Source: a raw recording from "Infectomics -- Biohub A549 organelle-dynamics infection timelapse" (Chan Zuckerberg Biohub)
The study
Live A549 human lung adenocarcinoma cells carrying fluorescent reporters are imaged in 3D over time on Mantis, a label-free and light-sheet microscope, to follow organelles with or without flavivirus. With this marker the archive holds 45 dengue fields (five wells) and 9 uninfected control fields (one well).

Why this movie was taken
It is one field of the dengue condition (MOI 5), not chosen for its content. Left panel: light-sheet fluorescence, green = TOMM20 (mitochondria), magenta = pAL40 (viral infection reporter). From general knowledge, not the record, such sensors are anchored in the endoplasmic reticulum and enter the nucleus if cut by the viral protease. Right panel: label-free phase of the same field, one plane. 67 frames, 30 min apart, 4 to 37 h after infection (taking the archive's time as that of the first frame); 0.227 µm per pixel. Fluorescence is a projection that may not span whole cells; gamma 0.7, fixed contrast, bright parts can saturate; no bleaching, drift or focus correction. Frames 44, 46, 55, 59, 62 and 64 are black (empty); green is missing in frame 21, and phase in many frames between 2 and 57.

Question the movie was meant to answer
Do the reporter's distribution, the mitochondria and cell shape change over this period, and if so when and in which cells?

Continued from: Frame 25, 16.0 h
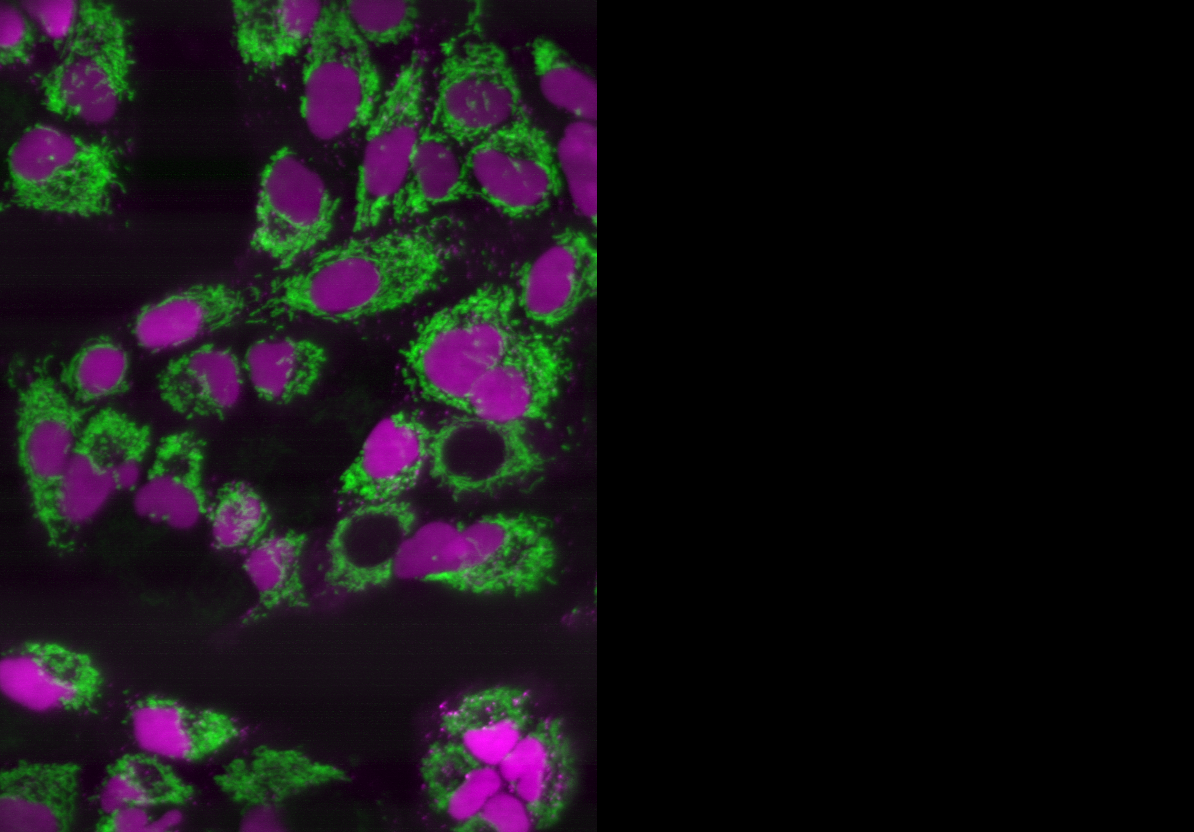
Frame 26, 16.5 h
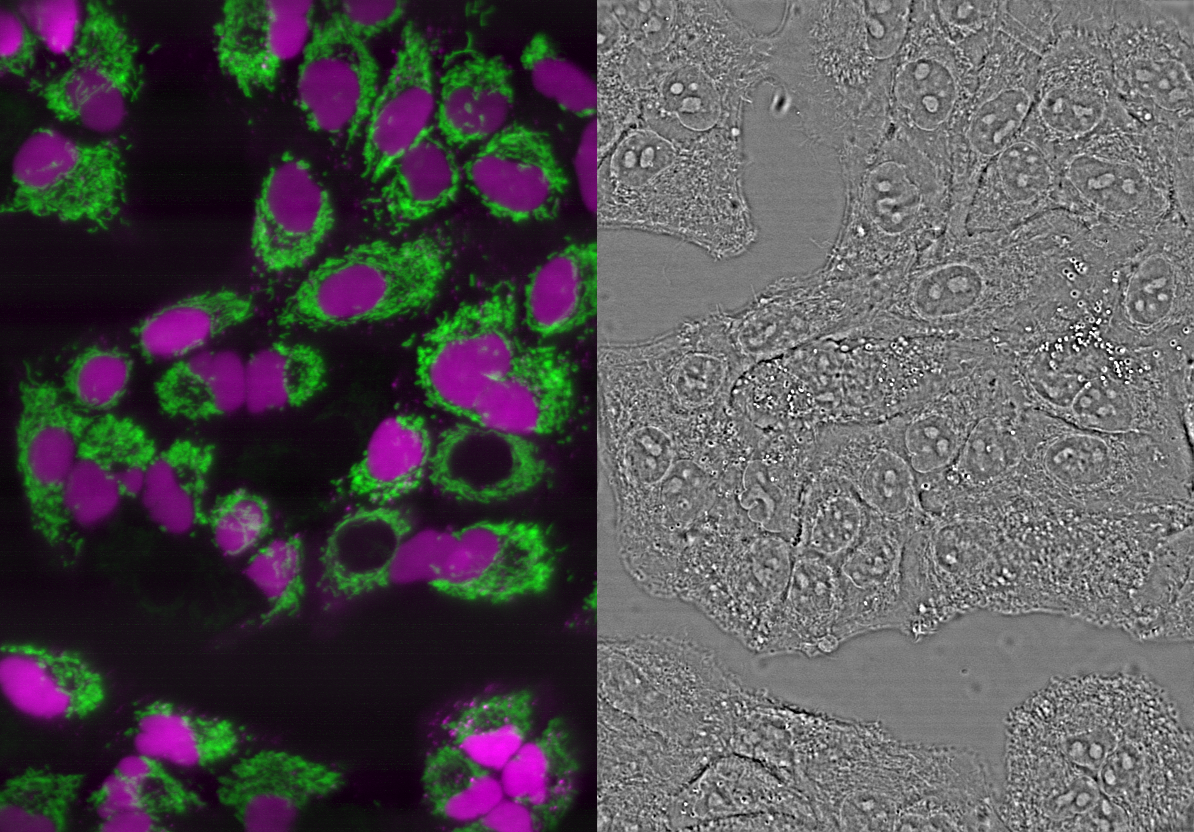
Two small cells in the left-central island bring their nuclei together, probably as a binucleate cell or as sisters that have not fully separated. At 16 h a gap separates their pAL40-filled nuclei; by 16.5 h the nuclei meet at a straight, narrow line, with TOMM20 networks on their far sides. Phase shows one granule-rich outline around both, with no clear boundary between them. Failed cytokinesis would fit, as would close contact between separate cells, and nothing ties it to virus.

Farther left, a small filled body still lies between the two nuclei born at 13 h. It was joined to the left one by a thin neck at 14.5 h, so a nuclear bud is more likely than a micronucleus, though the neck is hard to see now.

Elsewhere the state holds: two cells still exclude pAL40, and one of them shows ordinary nucleoli in phase. Filled neighbours are equally flat, so nuclear reporter and cell shape remain uncoupled. Mitochondria look somewhat coarser in the large paired cell, but a shift in sampled depth could explain that.

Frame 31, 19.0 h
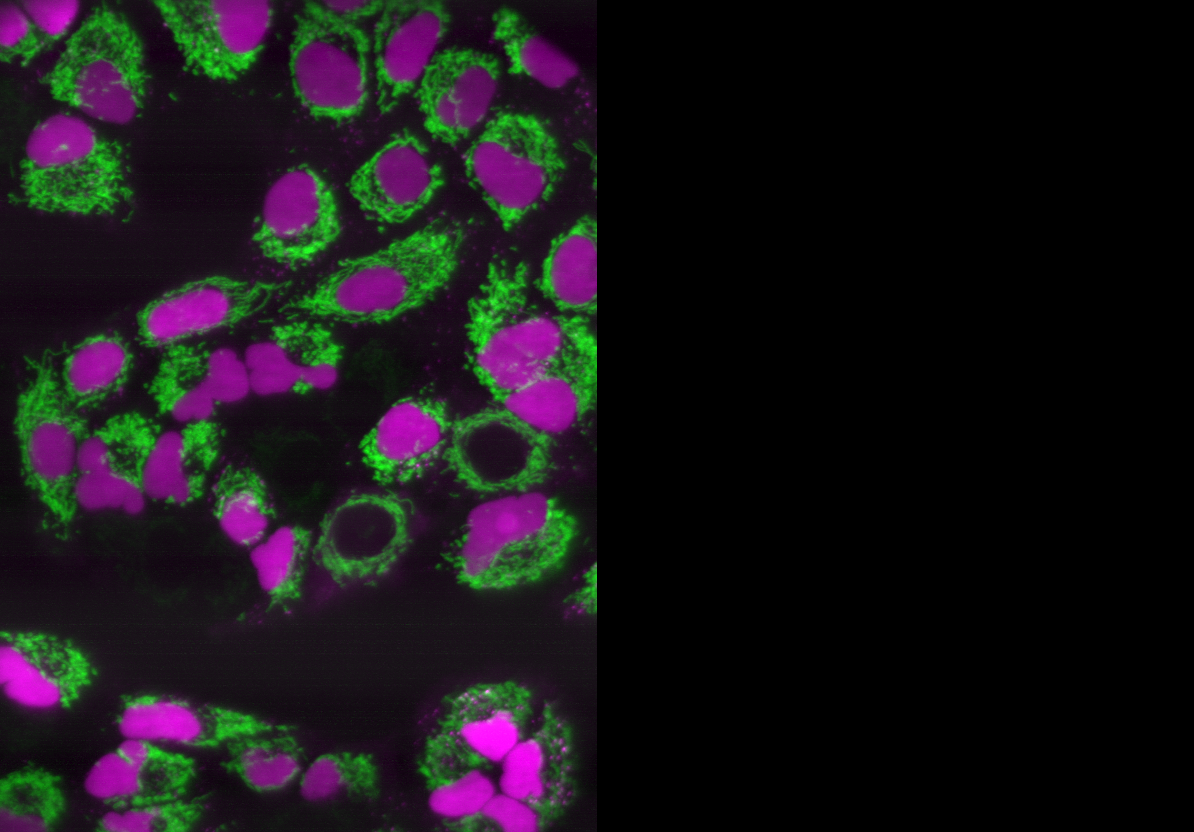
Several cells with pAL40-filled nuclei are bending those nuclei into lobes, while a less bright neighbour still divides normally. In the small left-central pair, the nuclei stay pressed together, but from 17.5 h the right one pushes out a knob. By 19 h both curve around their TOMM20 clusters. Microtubules and motors gathered at a centrosome there could indent a soft nucleus. Both strongly lobed groups in the left half are daughters of divisions that ended at about 13 and 16 h, so an uneven exit from mitosis is as plausible. No cell shows lobing to be viral. Farther left, the small bud is broadly continuous with its nucleus again, as a third lobe.

Near the lower edge, a broad cell rounds up at 18.5 h as its nuclear reporter disperses and its TOMM20 signal thins. By 19 h two small daughters have refilled nuclei.

Two cells still exclude pAL40 despite clear TOMM20 networks. Mitochondria stay largely tubular elsewhere, and most cells were flat when last seen in phase at 18.5 h, so marked nuclear filling still brings no general collapse.

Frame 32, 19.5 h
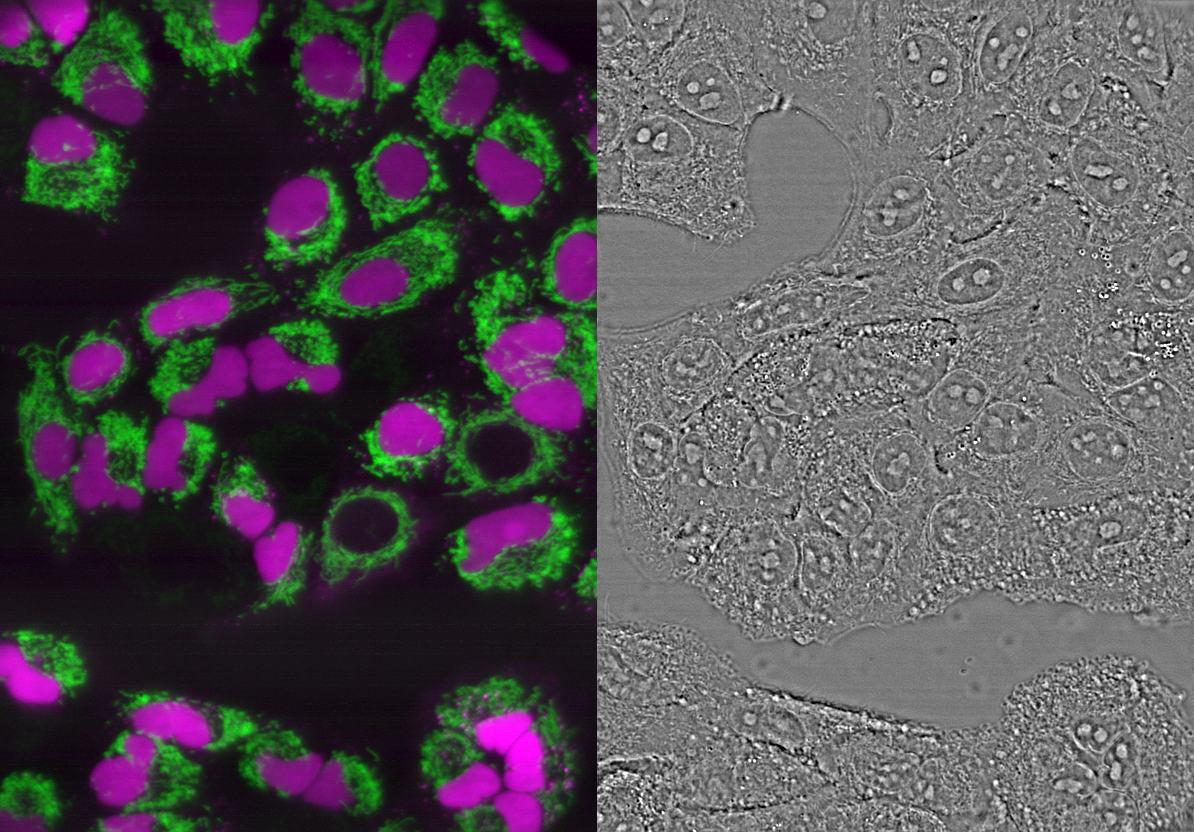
The latest daughters near the lower edge are leaving mitosis normally. Their nuclei have enlarged and now touch, still filled with pAL40, while TOMM20 tubules spread around their outer sides. Sister nuclei often drift back together as cells respread before abscission is complete, so contact alone does not show failed division. The two small cells left of the lower reporter-excluding cell have also brought their nuclei together.

Nuclear lobing persists. The right-hand nucleus of the left-central pair keeps its knob on a neck 4 to 5 µm wide, which makes a brief squeeze less likely. In the lower-right cluster, returned phase shows four nuclei crowded around a common centre, with thin curved lines between them. They are two sister pairs from divisions several hours apart, one at 5 to 6 h and the other at 10 to 11 h. Nuclei in one cytoplasm usually enter mitosis together, so at least two cells are present and tight packing is more likely than one multinucleate cell.

Both excluding cells still have dark nuclei with ordinary nucleoli. Filled neighbours are equally flat, with largely tubular mitochondria, so the reporter response still has no general structural counterpart.

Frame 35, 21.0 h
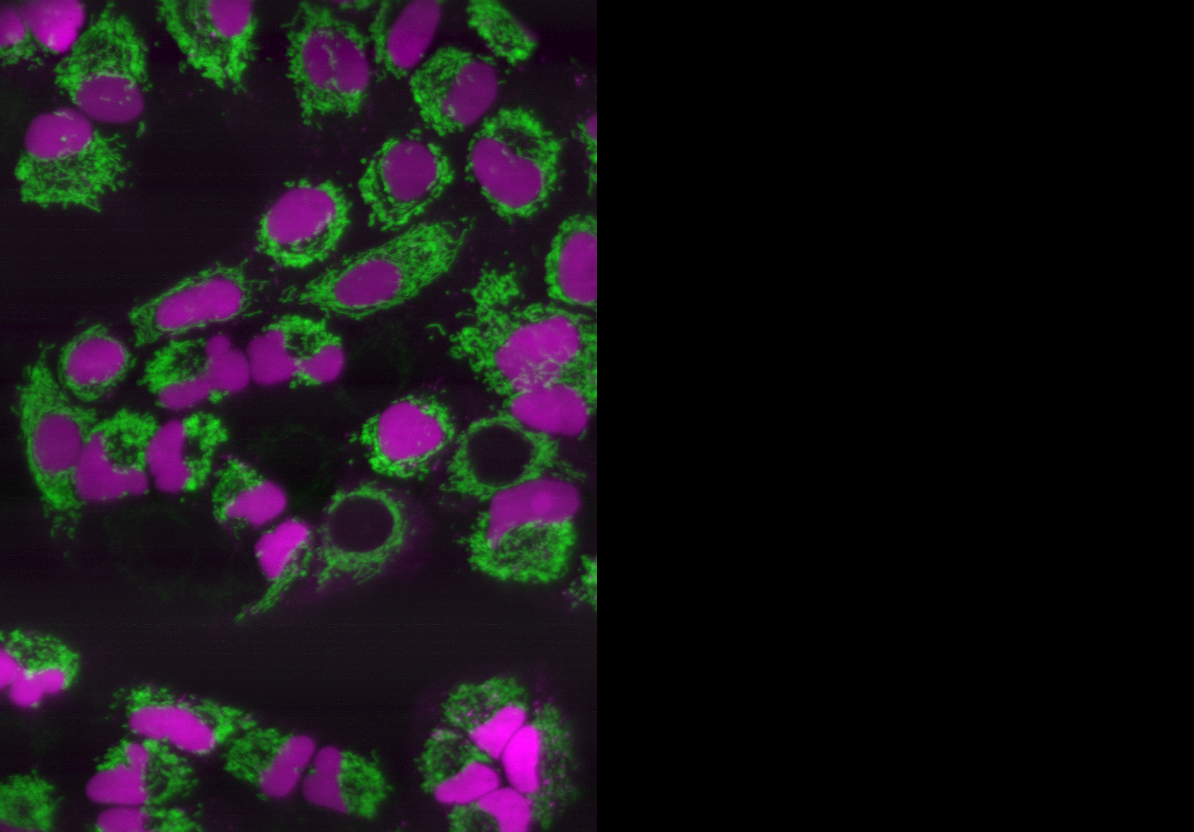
The interphase cells are repositioning nuclei and mitochondria, with no new rounding or division visible. In the left-central pair, TOMM20 tubules now run across the neck of the right-hand nucleus, but pAL40 stays continuous through it: the neck is about 5 µm wide at 19.5 h, narrows to about 3 µm at 20.5 h and is about 4 µm at 21 h. This is one bent nucleus with a flexible waist, not fragmentation. Mitochondria packed into the notch fit indentation by a centrosome-centred microtubule array, though a malformed post-mitotic nucleus could simply leave room for them.

The recent daughters near the lower edge part their nuclei slightly by 21 h, which weakens the case for failed division. Of the two small cells beside the lower reporter-excluding cell, one extends a tail of TOMM20 tubules, probably along microtubules as it elongates.

Both excluding cells keep dark nuclei. Phase at 20.5 h still shows flat cells with nucleoli, and mitochondria remain largely tubular, so sustained nuclear reporter still brings no general structural damage.

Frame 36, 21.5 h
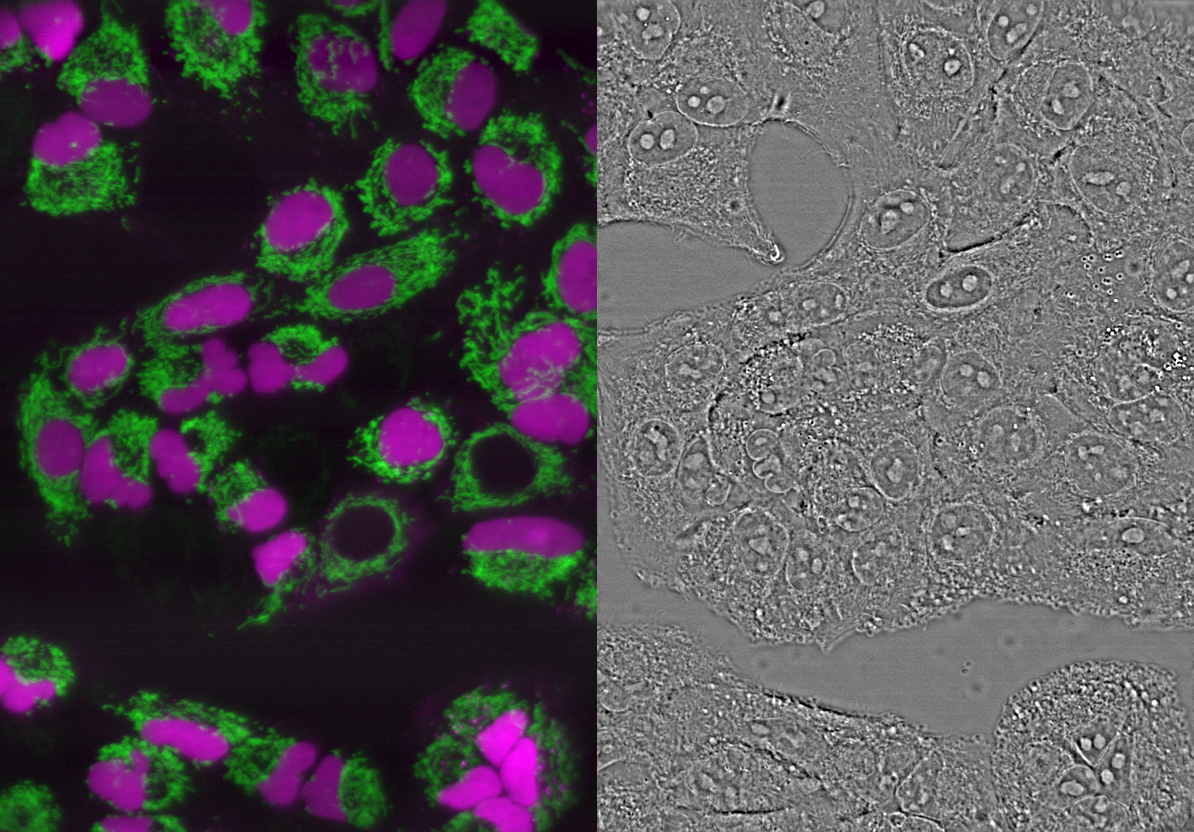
The cells keep reshaping filled nuclei without breaking them, and one nucleus has now changed form within half an hour. Below the upper reporter-excluding cell, a nucleus that curved over a ring of mitochondria has stretched into a long, smooth ellipse, with the TOMM20 network gathered along one side. Cell spreading or cytoskeletal pulling could flatten and rotate it, so this need not be damage. Its brighter pAL40 spot coincides with a large nucleolus in phase, so freed reporter also collects there.

In the left-central pair, the right-hand nucleus keeps a bridge about 4 µm wide between its two lobes, with mitochondria lying over part of it. This supports one lobed nucleus, not fragmentation. Its partner and a neighbour below also have knobbed nuclei, and phase shows a folded nuclear outline among them, so lobing is not just a reporter artefact.

Both excluding cells still have dark nuclei and ordinary nucleoli. Cells remain flat and mitochondria largely tubular, with no new rounding or division.

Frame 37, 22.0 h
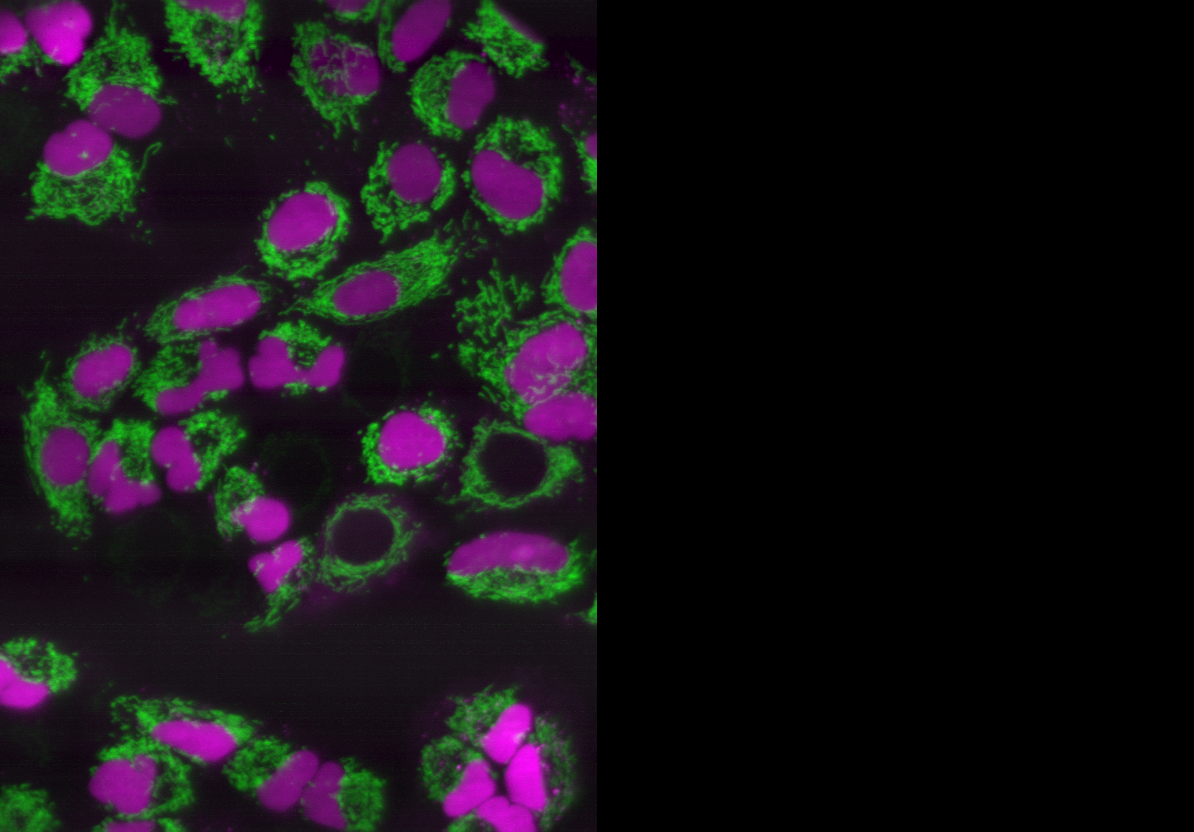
The lobed cells hold their nuclear shapes over this half hour, so the bending does not lead straight to breakup. In the left-central pair, the right-hand nucleus is a clear U with pAL40 continuous through its base and TOMM20 tubules packed in the hollow. This strengthens the single-nucleus reading and fits mitochondria gathered around a centrosome in the indentation, though the centrosome itself is unlabelled.

In the lower-right cluster, narrow dark gaps separate the four nuclei, and the mitochondria form distinct groups outside each one. This agrees with their origin from two separate divisions and favours tightly packed separate cells, although sisters may still be joined and phase is missing.

Both excluding cells still keep pAL40 out of their nuclei. Networks remain tubular, aligned along the elongated cell, and no new division is visible, so sustained nuclear reporter still brings no general mitochondrial collapse.

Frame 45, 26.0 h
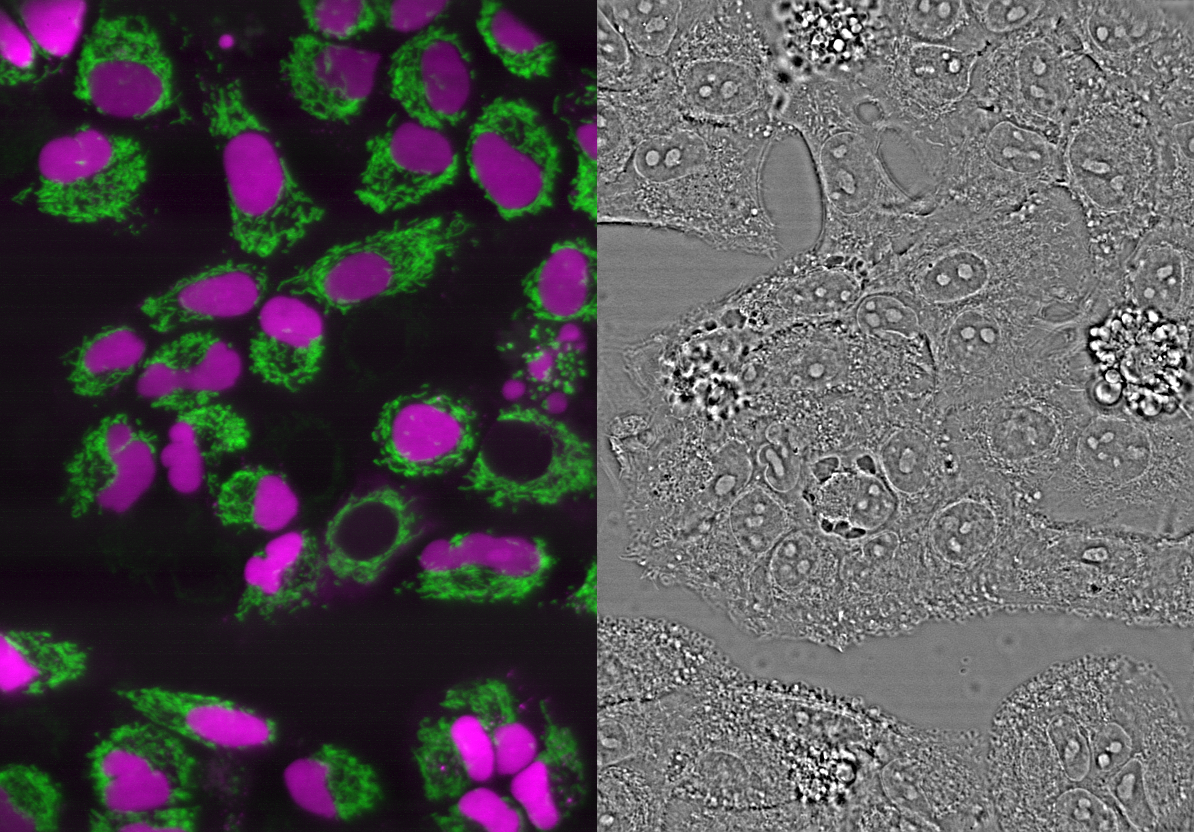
Some pAL40-filled cells are now dying, the first clear cell loss in this field. The large cell with paired nuclei at the right still has tubular mitochondria at 25 h. By 26 h it is a cluster of blebs holding separate pAL40-filled globules and TOMM20 dots, as expected when apoptotic caspases drive blebbing, nuclear breakup and mitochondrial fragmentation. Loss of both nuclei together supports a binucleate cell.

One recent lower daughter shows a shrinking, split nucleus at 24 h and only a condensed remnant at 25 h. The elongated left-edge cell has likewise shrunk to a small filled ball by 25 h, and a top-edge cell leaves a single bright globule by 26 h. Phase shows refractile clumps at or near these sites, probably their remains. Dengue can trigger apoptosis, but phototoxicity or earlier abnormal divisions could contribute.

One small left-central filled cell is now ringed by dark spaces in phase, absent at 21.5 h, as if it were pulling away from its neighbours, though its network is intact. Both excluding cells survive with tubular networks, as do most filled cells. The U-shaped nucleus closes around its mitochondria from 22.5 h and becomes compact by 26 h, so its lobing was reversible.

